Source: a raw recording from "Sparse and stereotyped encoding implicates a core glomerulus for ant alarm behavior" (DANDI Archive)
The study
The authors image odour-evoked calcium signals in the antennal lobe, the brain's first smell centre, of living clonal raider ants (Ooceraea biroi). They give alarm pheromones, general odorants or paraffin oil (negative control) to ask how alarm pheromones are represented across glomeruli and how alike this is between individuals.

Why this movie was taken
It is one of many recordings, from the unilateral alarm pheromone series, and was not chosen for what it shows. A worker 97-104 days into adulthood, expressing GCaMP6s in olfactory sensory neurons (ObirOrco-QF2, 15xQUAS-GCaMP6s; also ie1-DsRed), gets 3% 4-methyl-3-heptanone from 2.3 to 7.3 s. Right antennal lobe, two-photon; up is lateral, right is anterior, but the picture may be rotated or mirrored. Left panel: fluorescence, brighter when calcium rises in the axons. Right panel: largest dF/F among planes against the first two volumes, black 0% or less to white +150%; falls are not shown, and movement or depth drift can cause speckle, patches or bright edges. Maximum projection of 8 of 33 planes (35-140 µm deep, 15 µm apart), corrected for sideways shifts only; dim planes brightened. 40 volumes, about 1.2 s apart, 0-47.18 s; 0.385 µm per pixel.

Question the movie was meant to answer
Does fluorescence in the antennal lobe change around the odour stimulus, and if so where, when and for how long?

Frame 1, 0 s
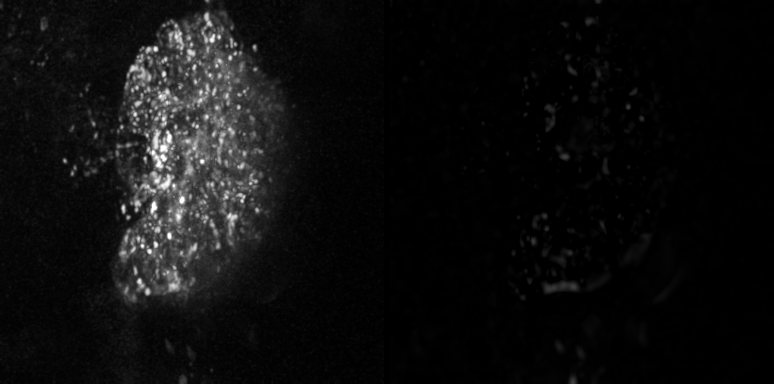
The antennal lobe is at rest, before odour: its sensory axons glow with baseline GCaMP6s, but nothing yet suggests an evoked calcium rise. Olfactory sensory neurons in the antenna carry odorant receptors together with the co-receptor Orco, and the Orco driver puts the sensor in these cells. Their axons run into the lobe and end in glomeruli, where they contact projection neurons and local interneurons, which are unlabelled here. In insects generally, neurons sharing a receptor converge on the same glomerulus, and clonal raider ants have roughly 500 of them. An odour that opens receptor channels makes these neurons fire, and calcium enters their terminals and triggers transmitter release, so the sensor reports the input to the lobe rather than its output.

The dense bright grains filling the lobe are probably axon bundles and terminal swellings; their brightness reflects sensor amount and resting calcium as well as activity. The scattered grains beside it may be incoming axons. The dF/F panel has only faint scattered flecks and edge streaks, as expected for a volume that is itself part of the baseline. From 2.3 s, 4-methyl-3-heptanone will test whether this alarm pheromone recruits a few glomeruli or many.

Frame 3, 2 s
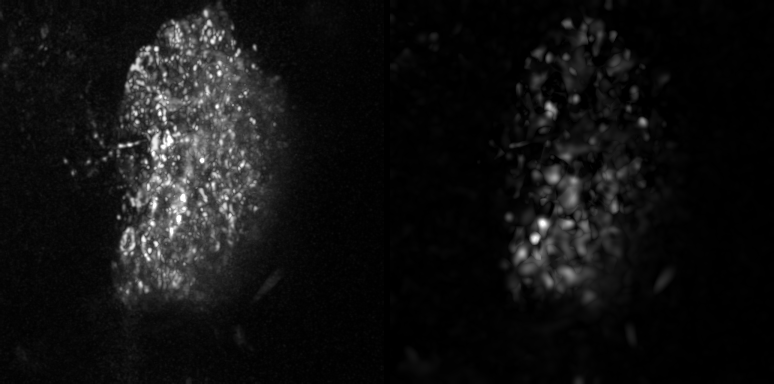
The lobe has probably shifted in depth just as the odour begins, so a calcium response cannot yet be separated from movement. In its medial part (if the stated orientation holds), solid grains have gone and ring outlines, probably glomeruli rimmed by sensory axons, have sharpened, although at least one was already visible at rest. The medial lobe changed about as much between the two volumes before odour, so the brain was already moving. Calcium entry should brighten terminals in place, whereas a brain moved by haemolymph pumping or muscle contraction brings other glomeruli into each plane.

The dF/F signal is now patchy across much of the lobe, strongest in two compact spots near those rings. This is also the first volume outside the baseline, so some contrast is expected even without odour. Early receptor input is unlikely to explain much of it, because this volume falls about when delivery starts and odour must still reach the antenna. A true response should persist at fixed glomeruli in the coming volumes; movement should flicker or change place.

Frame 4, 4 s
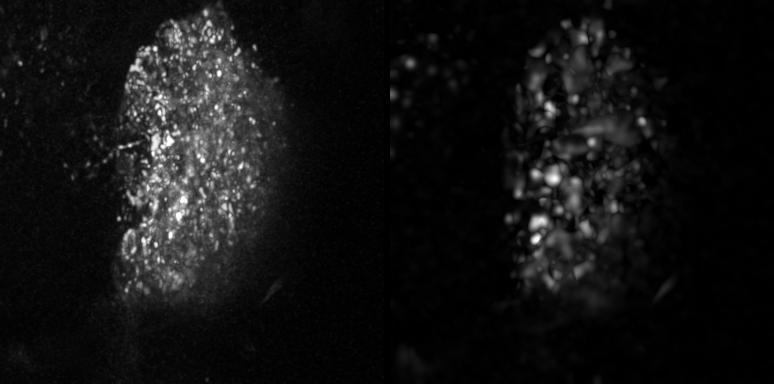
Odour has probably now reached the antenna, because a row of beads outside the posterior-lateral lobe, probably swellings along sensory axons, has lit up within one volume, about a second into delivery. Its brightest bead rose from little dF/F at 2 s to about 70%, and nearly doubled in fluorescence. Calcium entering firing axons would do this. A process sliding into view could appear as abruptly, but the same row lit at the same moment in another trial of this odour in this ant, which movement would hardly repeat.

Signals inside the lobe are less clear. The two compact posterior-medial spots have stayed in place, one rounded patch near mid-lobe has brightened with a small neighbour beside it, and a broad, smooth streak has appeared toward the anterior side. Several of these had begun by 2 s, before the beads responded, and ring outlines have gone from the fluorescence, so tissue probably moved in depth again. Persistence alone is a weak test, because a brain that stays displaced would also give fixed spots; decay after odour ends, while the anatomy stays put, would be more telling.

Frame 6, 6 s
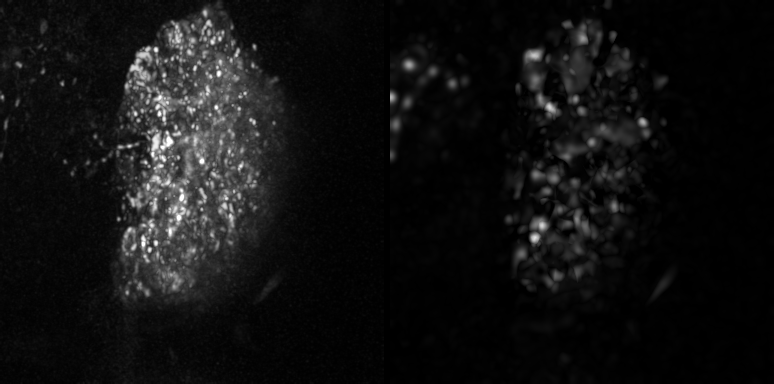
Receptor axons in a posterior-lateral glomerulus, or two neighbours, are now probably taking in calcium in response to the odour. This body, about 13 by 9 µm, has brightened in place over both volumes and is now about 15% brighter than before odour relative to a neighbouring glomerulus, while the grains capping it have stayed put. In another trial of the same odour in this ant, the strongest response began at 5 s in the same part of the lobe. The beaded row outside peaked at 5 s and has started to dim with odour still on, as adapting receptor neurons might.

The rounded mid-lobe patch has lost most of its signal during delivery. Inhibition of its terminals by local interneurons could cut calcium entry, but GCaMP6s releases calcium slowly, and the grains of the medial lobe rearranged in the same volume, so a shift in depth is probably at least part of the cause. The compact posterior-medial pair persists, but it was already bright at 2 s, before the beads responded, so it is probably mostly displaced tissue.

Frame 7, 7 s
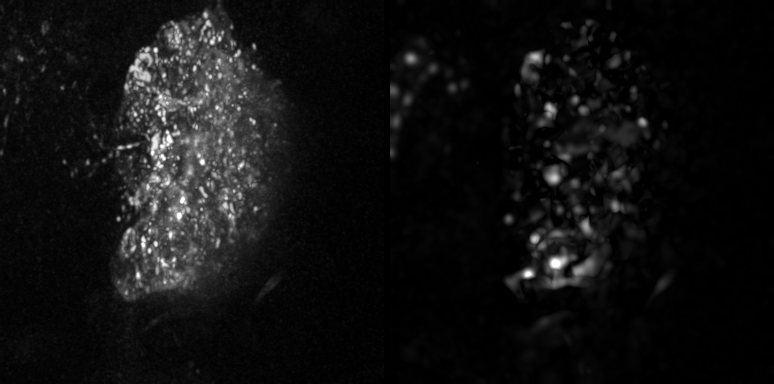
As odour delivery ends, the posterior-lateral glomerulus holds its probable odour response, while the medial lobe shifts beneath its own dF/F. The glomerulus is now about 25% brighter relative to its neighbour than before odour, with the grains around it unchanged, so calcium entry is likelier there than displacement. The beaded row outside keeps dimming slowly, which fits calcium clearing from adapting axons.

The strongest dF/F so far lies in the medial lobe, and is probably mostly movement rather than a late surge of receptor input. The fluorescence there has been rebuilt within one volume: a sharp, curved lobe margin and ring outlines, probably glomeruli, have replaced loose grains. Two intense spots and curved bands of dF/F follow that new anatomy, with a faint arc beyond the lobe. Calcium entry could add to the spots, but would not redraw the margin. The mid-lobe patch has brightened again in the same place, which makes adaptation an unlikely cause of its earlier drop, and one of the posterior-medial pair has almost vanished.

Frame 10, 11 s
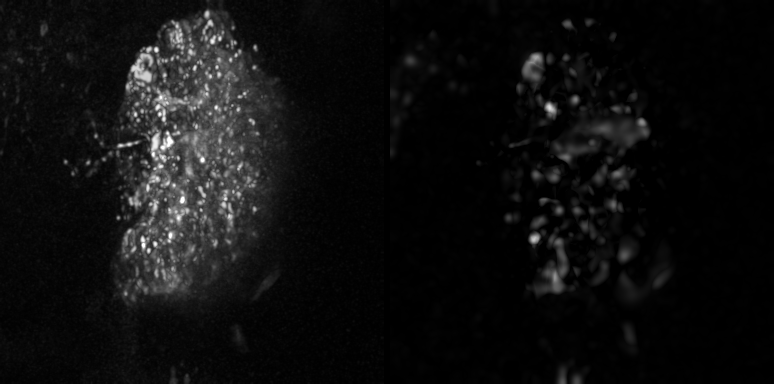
The posterior-lateral glomerulus keeps its calcium raised about 4 s after delivery, the clearest response within the lobe, even though the brain is rocking in depth. It is now about 30% brighter relative to its neighbour than before odour. A compact patch in the anterior lobe was strongest at 8-10 s and has dimmed. It may be a second, slower glomerulus, because another trial of this odour in this ant raised one at the same place and peaked at 10 s, although movement had already added haze there by 2 s. The beaded row outside has faded to about a third of its peak, more like calcium clearing from axons than continuing displacement.

The mid-lobe patch dimmed, recovered and dimmed again in successive volumes. GCaMP6s in receptor axons is unlikely to fill and clear that regularly, so rhythmic movement, perhaps haemolymph pumping, is likelier. The two intense medial spots of 7 s were lost within one volume, fitting movement. The anterior-lateral streak has strengthened again, but lies in hazy tissue, so it is not a secure response.

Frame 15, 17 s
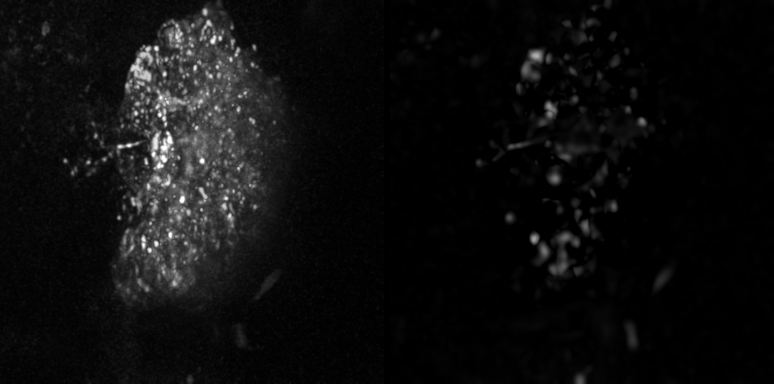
The odour response is now ending at different speeds in different sensory axons. The beaded row outside the lobe is back near baseline by about 15 s, and the compact anterior patch, a probable second glomerulus, was lost by 16 s. The posterior-lateral glomerulus is still about 25% brighter relative to its neighbour than before odour, some 10 s after delivery, with its surrounding grains in place. Lingering odour or slow receptor shut-off could keep its axons firing that long; another trial in this ant shows the same slow decline there.

The broad anterior-lateral streak is harder to read. Its dF/F strengthened at 12-13 s, then dropped sharply within one volume, leaving a faint inner band, so tissue slipping out of a plane is as likely as calcium clearing. The compact posterior-medial spot has fallen to about half its early value, without a smooth decay. The medial lobe still reshapes its dF/F from volume to volume, and the branched process beside the posterior margin has brightened. The mid-lobe patch held for two volumes, vanished and returned, so its rocking is less regular than I implied.

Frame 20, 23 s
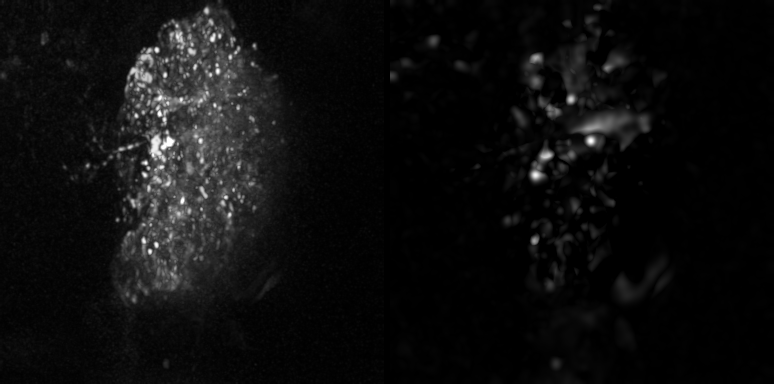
The lobe has probably been displaced again, which makes the anterior-lateral streak much weaker evidence of odour input. Its dF/F was faint at 18-21 s, then returned strongly in essentially the same region at 22 s and grew by 23 s, about 15 s after delivery ended. Receptor axons might fire spontaneously, but other tissue changed with it: the beaded cluster at the posterior margin became a compact clump, the branched process outside dimmed, and the curved medial dF/F pattern broke up, while broad arcs appeared beyond the medial lobe. The posterior-lateral glomerulus, by contrast, stays about 20% above its pre-odour brightness relative to its neighbour.

Until 22 s the mid-lobe patch appeared and vanished in alternate volumes, as two medial patterns took turns, so rocking was regular here after all. Calcium in separate axon terminals would hardly alternate together like this, whereas rhythmic movement sampled every 1.2 s could. The posterior-medial spot almost faded at 18 s and is only partly back, which also suits movement. Two intense spots new at 23 s, near the streak and posterior cluster, arrived with the displacement; local calcium remains possible but unproven.

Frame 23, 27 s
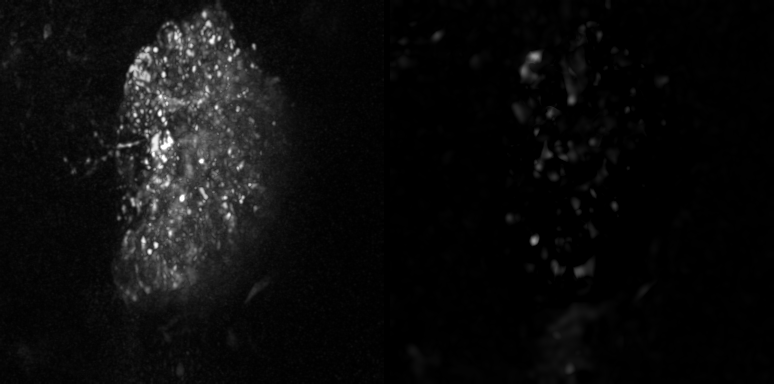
The anterior-lateral streak has gone again, and its repeated return and loss without odour make depth movement the likeliest explanation for it. Its dF/F stayed strong at 24 s and weakened by 25 s, with a thin tail reaching toward the posterior side, then fell almost to nothing within one volume. Calcium bound to GCaMP6s in receptor axons would normally clear more gradually, whereas a tissue layer leaving the imaged planes could vanish this fast.

The two intense spots that were new at 23 s were lost or much dimmer one volume later, too brief to support sustained glomerular input. A narrow lateral wedge, absent at 24-25 s, reappeared as the streak vanished, and glomerulus-like rings sharpened at the lateral lobe, so the view probably changed again. Total dF/F is now low, perhaps because tissue lies closer to its baseline depth. In that near-baseline view, the posterior-lateral glomerulus is still about 20% brighter relative to its neighbour than before odour, so part of its odour-driven calcium probably persists about 20 s after delivery. The posterior-medial spot recovered at 24 s and is weakening again, more like shifting tissue than decay.

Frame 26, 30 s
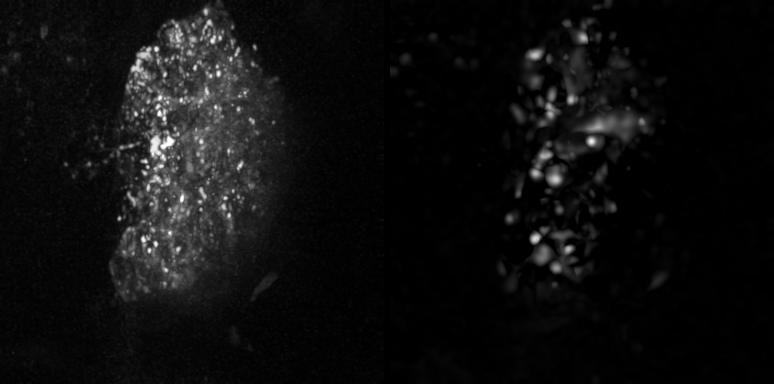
The lobe is probably drifting away from its baseline depth again, because dF/F climbs over three volumes in many places at once, 21-23 s after odour ended. The anterior-lateral streak returned abruptly at 28 s and strengthened by 30 s, and a compact spot beside it brightened at 29-30 s. The mid-lobe patch, which earlier flickered, grew steadily into a rounded, probably glomerular body, and further spots joined it in the medial lobe.

A steady climb could mean calcium building up in receptor axons, and spontaneous firing cannot be excluded. But the posterior cluster was reshaped, the lateral rings blurred, and the slender process outside the lobe shifted as the faint arcs beyond the medial lobe disappeared, so the tissue itself moved. The posterior-lateral glomerulus kept its raised brightness until 29 s, then lost its rounded lower part within one volume, so movement has probably carried it partly out of view and the end of its odour response can no longer be followed. The posterior-medial spot is bright again. None of the new rises looks tied to the odour.

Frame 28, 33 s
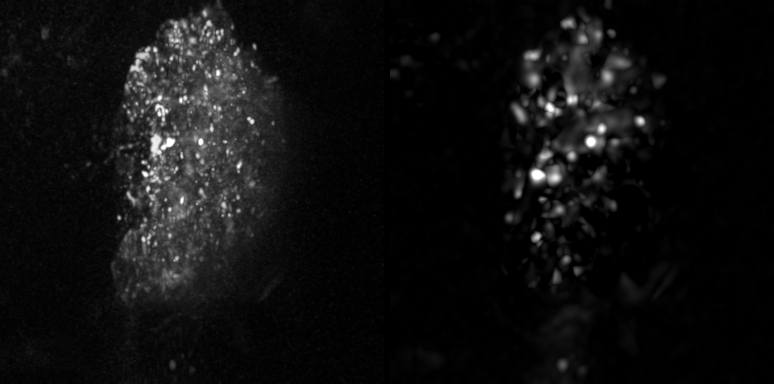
The lobe is probably still drifting in depth, because over two volumes, 24-26 s after odour ended, neighbouring structures change in opposite directions. The anterior-lateral streak held at 31 s, then lost its sharp core and about 40% of its dF/F by 33 s, while compact spots beside it and at the anterior edge kept brightening. The mid-lobe patch peaked at 31 s and dimmed as its posterior neighbour became intense. These spots match small bright grains sharpening in the fluorescence, probably axon swellings or bundles entering focus; spontaneous calcium in a few axons remains possible.

Tissue outside the lobe moved too: the branched posterior process faded, the slender process beyond the medial lobe thinned and dimmed, and faint arcs and spots appeared beyond it. Most of the rounded medial signals I described as joining the climb at 30 s were lost within one volume, too fast for sustained glomerular calcium. The posterior-medial spot persists, somewhat dimmer. Again, nothing new is timed to the odour.

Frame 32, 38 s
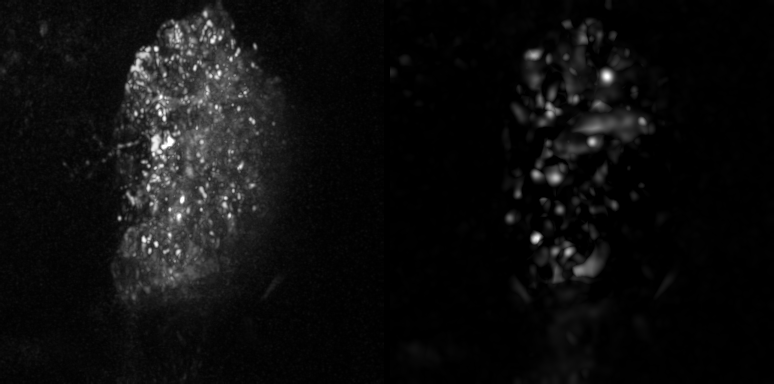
The lobe is probably still moving through the imaged planes, 27-30 s after odour ended, though one glomerulus-sized signal could include spontaneous calcium. The mid-lobe patch brightened sharply by 34 s, so its peak at 31 s was not its last; it held through 35 s, then fell by 36 s. Bursts of receptor firing followed by GCaMP6s decay could look like this. But its posterior neighbour and the spot beside the anterior-lateral streak dimmed over the same volumes, and the small bright grain matching that last spot faded from the fluorescence, as if axon swellings were leaving focus.

The streak, which had weakened at 33 s, recovered in one volume, then faded by about a third by 38 s. By then the branched process outside had sharpened and the medial lobe was redrawn with rounded outlines, as a crescent-shaped dF/F patch appeared at its edge. That favours new tissue entering the planes. The posterior-medial spot still persists, so no decay links it to the odour.

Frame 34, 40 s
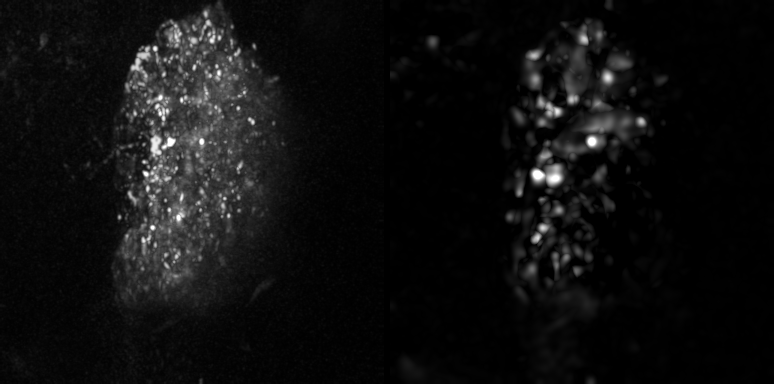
The lobe has probably moved back toward a depth it passed through earlier, because signals that faded together by 36 s have returned together, 32-33 s after odour ended. The mid-lobe patch, its posterior neighbour and the compact spot beside the anterior-lateral streak all brightened sharply by 39 s and stayed intense at 40 s. A small bright grain, probably an axon swelling, reappeared in the fluorescence where that last spot lies. Coordinated spontaneous firing could also make separate terminals rise together, so some calcium cannot be excluded.

Movement again accounts better for the surroundings: the medial crescent shrank to a fragment and was gone by 40 s, the branched process outside faded, and ring outlines, probably glomeruli, sharpened in the posterior and medial lobe. The streak persists, slightly dimmer. The posterior-medial spot has weakened and gained a close companion, so even this long-lasting signal is changing with the view, far too late to mark odour decay.

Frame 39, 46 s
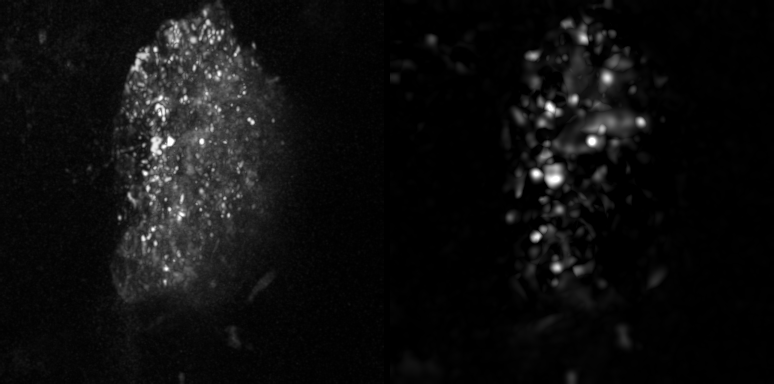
The lobe probably dipped away from its 40 s depth and came back, so the last volumes add no evidence of odour-driven input, 34-39 s after delivery ended. The posterior neighbour and the spot beside the streak dimmed first, at 41 s. The mid-lobe patch followed at 42 s as they partly recovered, and all three were intense again by 45-46 s. I stressed that these signals changed together, but here they fell out of step, as structures at different depths might; independent spontaneous firing of receptor axons remains possible.

The anterior-lateral streak also dipped by about a quarter at 41 s, recovered by 42 s and then stayed up. Tissue beyond the medial lobe appeared by 42 s, nearly vanished at 45 s and returned at 46 s as the branched process faded, so movement continued. The posterior-medial spot persists. These late signals are unlike the beaded axons outside the lobe and the posterior-lateral glomerulus, which brightened in place soon after odour began; movement this large could still hide other, modest responses.

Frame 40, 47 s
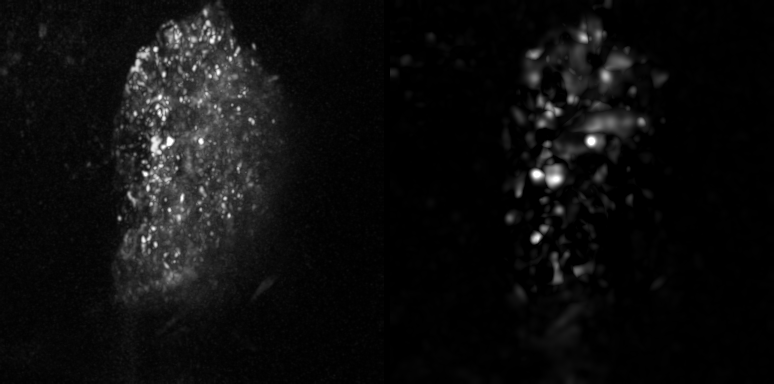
The lobe ends the recording still moving in depth, about 40 s after odour delivery ended, with no sign of a late return of receptor input. The mid-lobe patch, its posterior neighbour and the spot beside the anterior-lateral streak stay intense, the neighbour slightly brighter, while several compact lateral spots dim and a rounded medial spot gives way to elongated fragments. The compact tissue beyond the medial lobe that had come into view at 46 s is lost again, leaving faint arcs, and the medial margin softens, so the planes probably cut different tissue once more.

The posterior-medial spot and its companion also remain. Signals still strong this late are probably largely mismatch with the two-volume baseline, although ongoing spontaneous firing in some receptor axons cannot be excluded. The beaded axons outside the lobe have stayed dark since their early response, so 4-methyl-3-heptanone activated at least those axons, one posterior-lateral glomerulus or pair, and perhaps an anterior one. Tracking each glomerulus through depth would be needed to find any others and to time the end of the glomerular response.

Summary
Olfactory sensory neurons carry odour information from the antenna to glomeruli in the antennal lobe. Receptor opening makes them fire, calcium enters their axons, and GCaMP6s brightens, so the sensor reports input to the lobe. At 0 s the lobe showed baseline fluorescence and little dF/F. Patches spread across it at 2 s, as grains rearranged, probably through movement in depth. Between 2 and 4 s, about a second into delivery, a beaded row outside the posterior-lateral lobe, probably sensory axons, lit up; it peaked at 5 s and was near baseline by about 15 s. From 5 s a posterior-lateral glomerulus, or pair, brightened in place and stayed 20-30% above its pre-odour brightness, relative to a neighbour, until 29 s, when movement took part of it from view. An anterior patch, strongest at 8-10 s and lost by 16 s, may be a second glomerulus. The anterior-lateral streak, the mid-lobe patch and the posterior-medial spot came and went without following the odour, and many were as strong at 31-47 s; movement probably explains most of these, though spontaneous firing remains possible.

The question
Yes, in a few places, on top of large movement. The beaded axons outside the lobe responded between 2 and 4 s, dimmed from 5 s with odour still on, and recovered by about 15 s. The posterior-lateral glomerulus rose from 5 s, was strongest at about 7-12 s, and stayed raised for at least 20 s after delivery. An anterior glomerulus probably joined until about 14 s. Another trial of the same odour in this ant lit the same bead row and the same lobe regions with similar onset, which chance movement would hardly do. Most other dF/F, including the broad rise at 2-4 s and the signals at 31-47 s, cannot be assigned to odour, and modest responses could be hidden. Few responding glomeruli would fit other clonal raider ants, in which only a small fraction of about 500 respond to alarm pheromones (PMC11265976).

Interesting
1. The beaded axons began to dim during delivery, whereas the posterior-lateral glomerulus stayed bright for over 20 s. This could reflect different receptor types, adaptation or calcium handling in axon and terminal; I am fairly confident of the difference, not its cause. Tracing the beads to their target and imaging both while varying pulse length could test it.

2. The mid-lobe patch and medial patterns alternated between volumes until 22 s, suggesting rhythmic brain movement, perhaps haemolymph pumping or muscle contraction. I am fairly confident of movement, not its source. Fast single-plane imaging of a calcium-insensitive marker, with recordings of heart and muscle activity, could test this.

3. The mid-lobe patch and two nearby spots brightened together at 39-40 s but fell out of step at 41-42 s. This could be spontaneous firing of separate receptor axons, though structures at different depths would do the same; confidence is low. Finely spaced imaging with three-dimensional registration, without odour and after silencing or removing the antenna, would help.

